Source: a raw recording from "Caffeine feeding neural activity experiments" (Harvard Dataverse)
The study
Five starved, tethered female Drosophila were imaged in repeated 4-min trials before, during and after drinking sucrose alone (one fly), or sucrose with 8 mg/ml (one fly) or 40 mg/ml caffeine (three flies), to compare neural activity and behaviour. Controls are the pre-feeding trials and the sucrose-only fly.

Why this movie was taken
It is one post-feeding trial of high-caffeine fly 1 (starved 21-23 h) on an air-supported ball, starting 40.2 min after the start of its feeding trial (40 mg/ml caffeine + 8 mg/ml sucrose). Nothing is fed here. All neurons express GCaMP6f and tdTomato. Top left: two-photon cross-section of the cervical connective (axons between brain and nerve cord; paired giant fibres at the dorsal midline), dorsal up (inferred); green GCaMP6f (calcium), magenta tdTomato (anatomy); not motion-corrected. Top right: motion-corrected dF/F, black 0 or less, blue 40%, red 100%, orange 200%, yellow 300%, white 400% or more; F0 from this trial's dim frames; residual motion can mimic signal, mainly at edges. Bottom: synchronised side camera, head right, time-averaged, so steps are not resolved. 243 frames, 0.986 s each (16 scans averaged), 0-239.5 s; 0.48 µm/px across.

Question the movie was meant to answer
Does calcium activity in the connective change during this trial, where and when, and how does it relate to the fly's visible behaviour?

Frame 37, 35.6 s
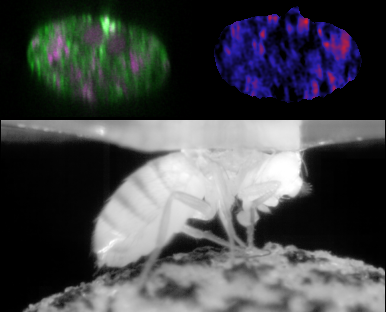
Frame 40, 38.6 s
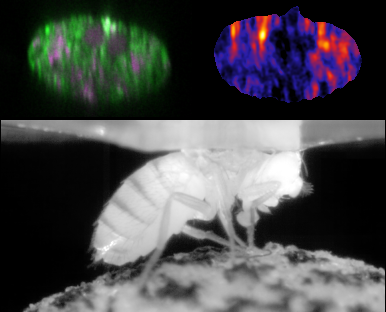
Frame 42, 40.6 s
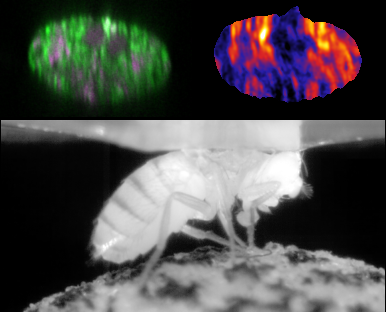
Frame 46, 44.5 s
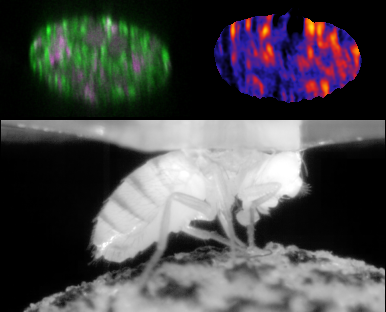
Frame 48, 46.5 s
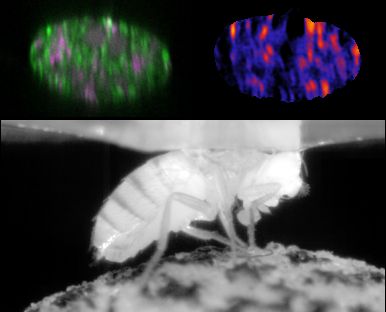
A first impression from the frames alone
A ten-second connective-wide calcium surge grows and drains in a fly that never walks. Frames and notes: mean dF/F rises from about 0.13 before the body adjustment at 35.6 s to about 0.9 at 42.6 s, then drains in steps with a pause at 46.5-48.5 s. tdTomato stays nearly steady. An equally large abdominal drop at 91 s produces no surge. The climb outlasts the movement by about 7 s, so feedback from that movement alone is a poor explanation. The noted comparison trials peaked near 0.2 (same fly, moving, 14 min after feeding) and 0.4 (another fly, unfed), each with its own F0. Inference: a brief arousal or neuromodulatory event, a seizure-like population burst, or store release adding to spiking. I recall, without being able to check, that the source study describes large connective-wide activity events after high caffeine, so the event class may already be known. The weak behavioural match and the stepped ending are the less expected parts.

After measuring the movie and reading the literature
Known caffeine activity wave, with small movements
In one trial about 40 minutes after a fly drank a strong caffeine solution, a roughly ten-second wave of calcium crossed the nerve fibres between its brain and nerve cord while it stood braced and made tiny movements, the same kind of wave the authors already published for this experiment.

This is one surge in 1 of 5 movies. The tests that would settle its class, normalising to this fly's pre-feeding trials and finding a second late trial, could not be run, and nothing here tests mechanism.

The surge is real. Mean dF/F climbs from about 0.13 at frame 35 to 0.88 at frame 44 (42.4 s) and returns to 0.12 by frame 55; the raw green channel agrees. A roughly 10% red rise follows the green change rather than the red anatomy, as bleed-through would, though that check is mixed in the other movies. Averaging and binning blur timing but could not create it. None of the four other movies has one; their largest mean is 0.42, in an unfed fly during movement.

Three parts of the first reading change. First, the fly does not go quiet after the 35.5 s jerk. Legs, head and mouth region stay active in frames 39-48, matched by 0, 1 and 0 of 202 other windows; the abdomen is not raised (69 of 202). So the argument that the climb outlasts movement fails. Feedback from movement alone is still a poor account: calcium rises about 6 s before the jerk, and a comparable mouth-head bout at frames 165-180 has mean dF/F of only 0.07. Whether the surge causes the movements is unknown.

Second, the midline is late and weak, not spared. The profiles at the giant-fibre position half-rise at 41.5 and 40.1 s. The left is later than all 163 control discs; the right is matched by at least 13, several in the midline column. Their slow decay (61.4 and 49.8 s) is the clearer feature: no control disc falls at or after 50 s.

Third, the plateau is present, but a sideways tissue shift at frame 52 follows its end.

The nearest paper, which I opened, is the source. Hermans et al. 2022 report large waves only in high-caffeine flies, more than 29 min after feeding, across the whole connective, with a rigid pose and micromovements, and giant fibres last and longest. This trial starts about 36 min after the feeding trial ended. It may be a plotted event, but I could not see the figures. The mismatch is that lateral dorsal axons rise level with or before medial ones, which 1 s frames cannot settle. The authors leave firing versus store release open. This is most likely an ordinary example of their main caffeine result.

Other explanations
1. Motion, focus or registration artefact (about 0.02). Against: green gain is axon-specific, tdTomato anatomy is stable, and red change follows green rather than red structure. For: bleed-through is not cleanly confirmed in all other movies, and fr52 has a tissue shift.

2. Ordinary movement- or arousal-linked activity (about 0.05). For: legs, head and mouth region move most in this trial during the surge. Against: larger movement in the other movies gives 0.42 or less; a comparable mouth/head bout at fr165-180 (mouth up to 4.28, head 1.87) has mean dF/F 0.07; abdominal jerks at fr26, 84 and 93 reach only 0.10-0.13; the rise precedes the jerk. Movements may still follow from, or add to, the wave.

3. Mechanisms inside the main explanation, none tested: profound firing, store release, spreading depolarisation or a failing animal. The paper leaves firing versus store release open, argues against terminal cell death because some flies had several waves, and says animals did not recover.

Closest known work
PMC9411199 (Hermans et al. 2022; opened): same dataset, drug, dose, delay, extent, sustained giant-fibre activity, rigid pose with micromovements. Differs: here dorsolateral and dorsomedial onsets are about level, and a 2 s plateau in the fall is not mentioned in the passages I read. Nothing else is left as new.

PMC10076225 (ascending neurons convey behavioural state; not opened, abstract only): background for movement-linked axon activity; no caffeine wave in the abstract.

PMC8044138 and PMC5579280 (spreading depression/depolarisation, including insects; not opened): possible analogues, different preparations and triggers.

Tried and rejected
- Motion, focus, repeated frames, clipping: not the cause.
- 'No movement during the climb': rejected for legs, head and mouth region; holds for the abdomen.
- My first draft said no later 12-frame window matched; retested before and after: 1 of 202 head windows does.
- 'Midline spared': rejected as stated.
- 'Both giant fibres last of all': narrowed; at least 13 of 163 control discs rise as late as the right one. Low amplitude does not explain lateness (amplitude-rise r=-0.15).
- Jerk as trigger: rejected, as the rise begins about 6 s earlier.
- Dorsomedial left-right peak lag (40.4 vs 41.9 s): one event, not claimed.
- Common brightness scale across movies: not possible.
- Literature searches gave nothing closer than the source paper.
- Projection and averaging: 16 scans averaged, 3x3 binning and smoothing blur timing below 1 s and small axons, so fine order could be altered; they could not create a 12-frame rise in one channel. The raw green panel shows it without the authors' motion correction. Trial-specific F0 affects size, not existence. Video averaging hides steps and fast tremor, so 'never walks' is only as seen at 1 s with a nearly still ball.

